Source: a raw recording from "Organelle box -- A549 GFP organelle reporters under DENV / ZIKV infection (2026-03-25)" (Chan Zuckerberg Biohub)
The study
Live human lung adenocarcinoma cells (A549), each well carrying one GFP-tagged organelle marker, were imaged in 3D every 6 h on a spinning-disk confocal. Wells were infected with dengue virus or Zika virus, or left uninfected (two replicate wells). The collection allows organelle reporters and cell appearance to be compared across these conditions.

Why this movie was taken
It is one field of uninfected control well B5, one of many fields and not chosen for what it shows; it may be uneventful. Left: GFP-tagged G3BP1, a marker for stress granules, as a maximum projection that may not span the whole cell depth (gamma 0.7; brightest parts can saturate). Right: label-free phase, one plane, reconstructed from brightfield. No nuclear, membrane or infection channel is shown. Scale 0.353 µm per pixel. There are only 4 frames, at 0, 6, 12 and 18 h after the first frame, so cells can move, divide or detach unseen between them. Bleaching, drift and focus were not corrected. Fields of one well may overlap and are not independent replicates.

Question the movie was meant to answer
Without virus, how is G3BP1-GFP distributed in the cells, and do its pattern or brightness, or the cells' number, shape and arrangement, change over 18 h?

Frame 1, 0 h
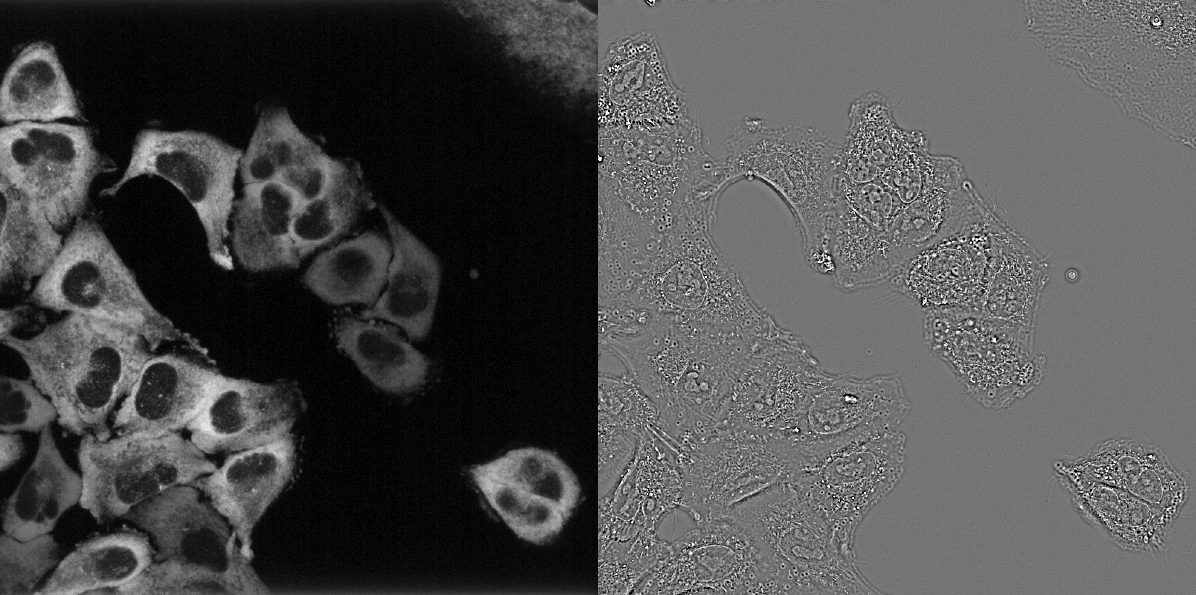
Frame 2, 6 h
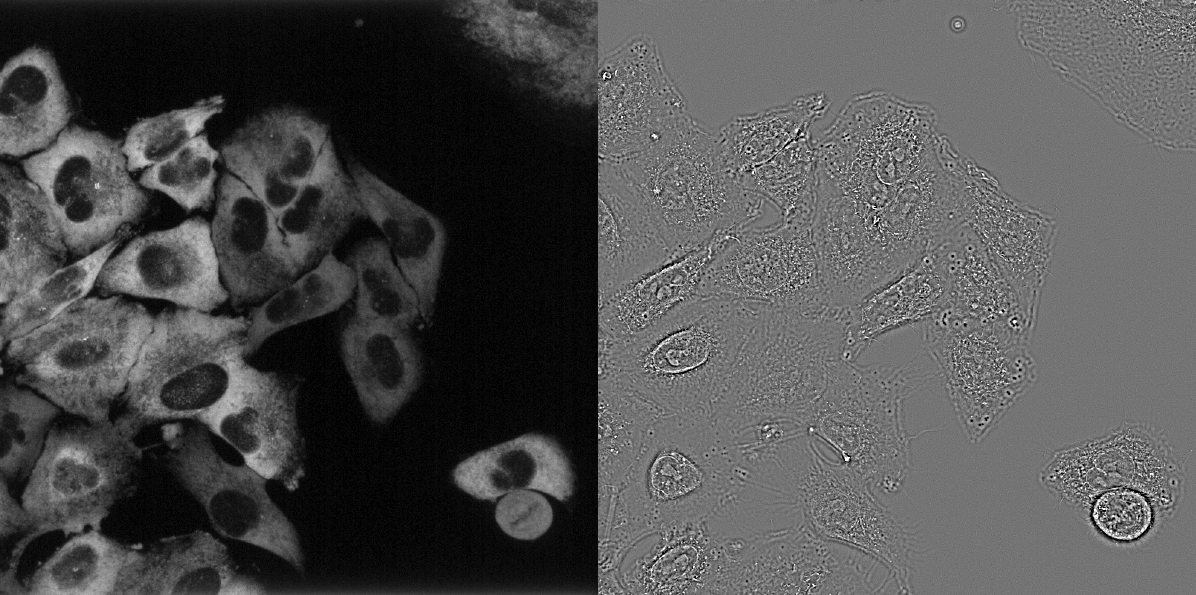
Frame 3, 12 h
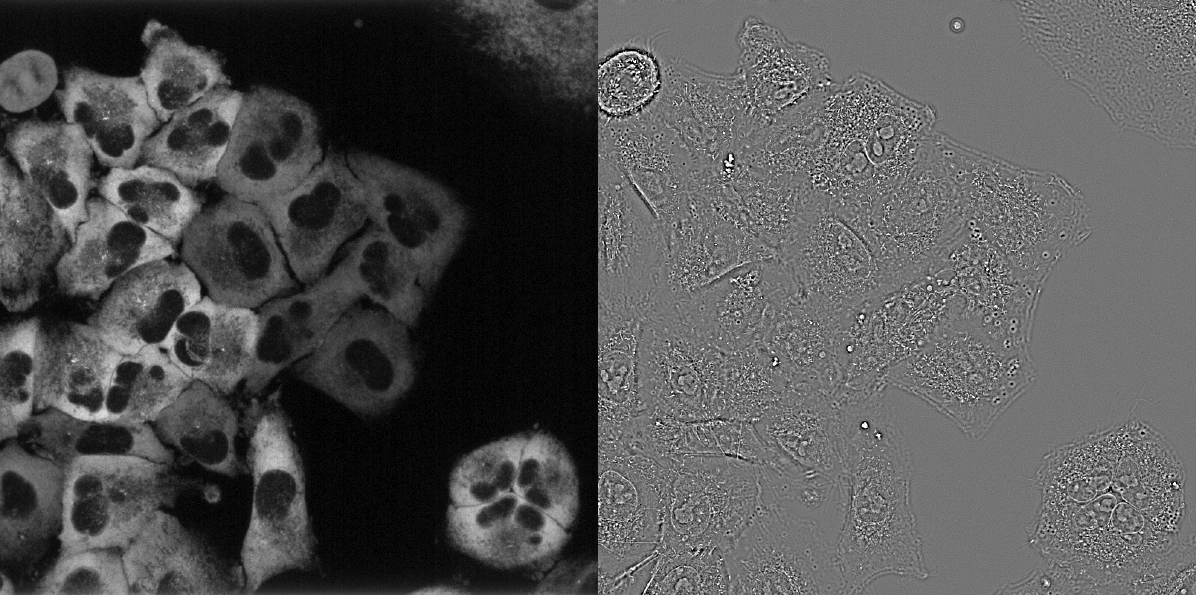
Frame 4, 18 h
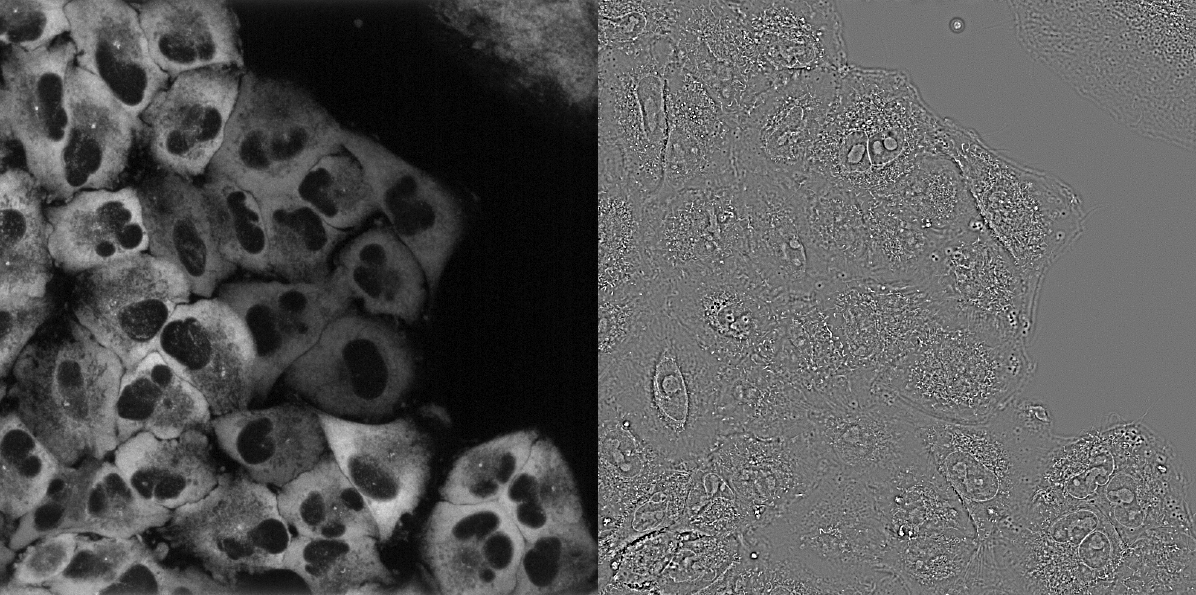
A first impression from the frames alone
Small round G3BP1-excluding bodies beside main nuclei seem more common at 12-18 h than at 0 h. At 0 h most sheet cells show one smooth or indented nucleus. At 12 and 18 h several cells show a main nucleus plus one or more small round bodies that exclude G3BP1: a bright cell with two satellites, a central cell with one cap-like satellite, a dim cell with a detached lobe, and a lower cell with about three profiles. Exclusion of a cytoplasmic protein fits micronuclei or nuclear lobes. If the rise is real, imperfect divisions during the recording, through baseline chromosomal instability, imaging light or reporter expression, are possible causes. It would matter for using this well as a control. Vacuoles also exclude G3BP1, and more cells are in view later, so the trend is uncounted and provisional.

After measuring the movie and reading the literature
Extra small nuclear bodies: common, rise unproven
Small dark bodies beside the nucleus were scored in 41 of 326 views of uninfected lung cancer cells; they became more frequent in one field but not in two fields of another uninfected well, so a general rise is not shown and the cause is untested.

G3BP1-GFP is cytoplasmic, so nuclei appear as dark holes. The first reader saw small dark bodies beside main nuclei at 12 and 18 h and asked whether they increase during filming. Decisive tests could not be run: there is no DNA stain, z-stack, unilluminated control or second usable GFP field from well B5.

The bodies are real image features. The cited cells show smooth, sharply bounded bodies beside the main nucleus, without saturation. Nuclear identity is inferred; in phase, larger colony lobes show an outline and nucleolus-like content, but small satellites are not resolved.

I scored 326 cell views in three uninfected fields, shuffled and flipped but only weakly blinded. In the main field, cells with a detached small body number 1/21, 0/23, 6/28 and 5/39 at 0, 6, 12 and 18 h. Early against late is 1/44 against 11/67, p=0.026. This is fragile: 0 h against 18 h gives p=0.41, omission of the low-contrast 6 h frame gives p=0.28, and surviving cells are recounted. Multi-profile nuclei go from 14/44 to 34/67, p=0.053, with 8/21 already present at 0 h.

In two fields of well A5 detached bodies stay at 13/93 and 16/122, p=0.84, and were present in 5 of 32 cells in one field at the first exposure. So the score finds early cases, and a rise over filming is not general.

Some evidence goes the other way. The multi-profile trend differs between the main field and A5 (interaction p=0.036), and late lobing is higher in the main field (p=0.019); for detached bodies the interaction is p=0.057. Clustering makes these values optimistic, but a field- or well-specific rise remains possible.

The maximum projection may fill small holes with cytoplasm above or below, hiding bodies; contrast was poorest at 6 h (ratio 0.259 against 0.17-0.20). At 0 h it was ordinary, edge sharpness was steady, and area per cell did not grow, so this explains part at most.

Apparent cell histories are mixed. A dim cell's body persists from 12 to 18 h, and its likely predecessor had two profiles at 6 h. One bright cell may have gained satellites after division (identity inferred). No faulty division was seen. Light or reporter as the cause of a rise is unlikely given flat A5, but untested directly.

The record has no paper. The nearest opened work counts micronuclei in control and treated A549 (PMC5590931); persistence through cell cycles is shown in live HeLa (PMC7502055). The most likely reading is ordinary nuclear irregularity in a cancer line: about one view in eight in these three uninfected fields, a baseline to remember when reading infected wells.

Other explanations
1. A real rise confined to this field or well, for example daughters of faulty divisions or entry of a more lobed clone: about 25%. For: the interaction and late multi-profile tests above; mitotic cells at 6 and 12 h; one bright 0 h cell is probably replaced by two at 6 h and by a cell with satellites at 12-18 h (identity inferred). Against: A5 fields, also with mitoses, are flat. No bad division was seen, so mechanism is untested.
2. Illumination or reporter raising the rate over time: about 4%. Against: A5 has the same reporter and time course and is flat, with only four exposures. A constant reporter effect is untestable here.
3. Projection or contrast hides bodies early: about 10% as the main cause. A maximum projection that may not span the cell can fill small holes with bright cytoplasm above or below; 6 h contrast is poorest (0.259). Against: 0 h ratio (0.200) is close to 12 h (0.192), edges equally sharp, area per cell steady.
4. Many bodies are vacuoles (separate question): about 15% for a substantial share. For: no DNA channel; some A5 cells hold many tiny holes. Against: most are as dark and sharply outlined as the nucleus; larger colony lobes show an outline and nucleolus-like content in phase, while small satellites are unresolved.

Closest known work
Nearest: PMC5590931 (opened at passages), cytokinesis-block micronucleus assay in A549; counts micronuclei per 1000 binucleated cells in control and ozone-exposed cells. Same line and probable structure; differs in blocked, fixed cells and no live series; numerical control rates were not readable in the text.
PMC7502055 (opened at passages): live HeLa H2B-GFP, most micronuclei persist through later cycles, and micronucleated cells form more new ones. Differs in line, DNA marker, etoposide.
PMC10620154 (opened at passages): strong blue light prolongs mitosis in RPE1; no match for 'micronucle'. Much heavier exposure.
PMC11880189 (opened, no match for A549): automated micronucleus counts from DNA stain.
PMC6505630 (abstract only), PMC3206950 (abstract only): micronuclei by missegregation or interphase budding.
Left as new: only an unreplicated time trend in one field; nothing established.

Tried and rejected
Threshold segmentation relative to local cytoplasm merged nuclei with cell gaps. An enclosed-ring hole detector found some known satellites but mostly gaps, and missed obvious ones. Loss of focus as sole explanation: edge sharpness flat. Cell spreading as explanation: area per cell steady. Tracking each body across 6 h gaps was not reliable.

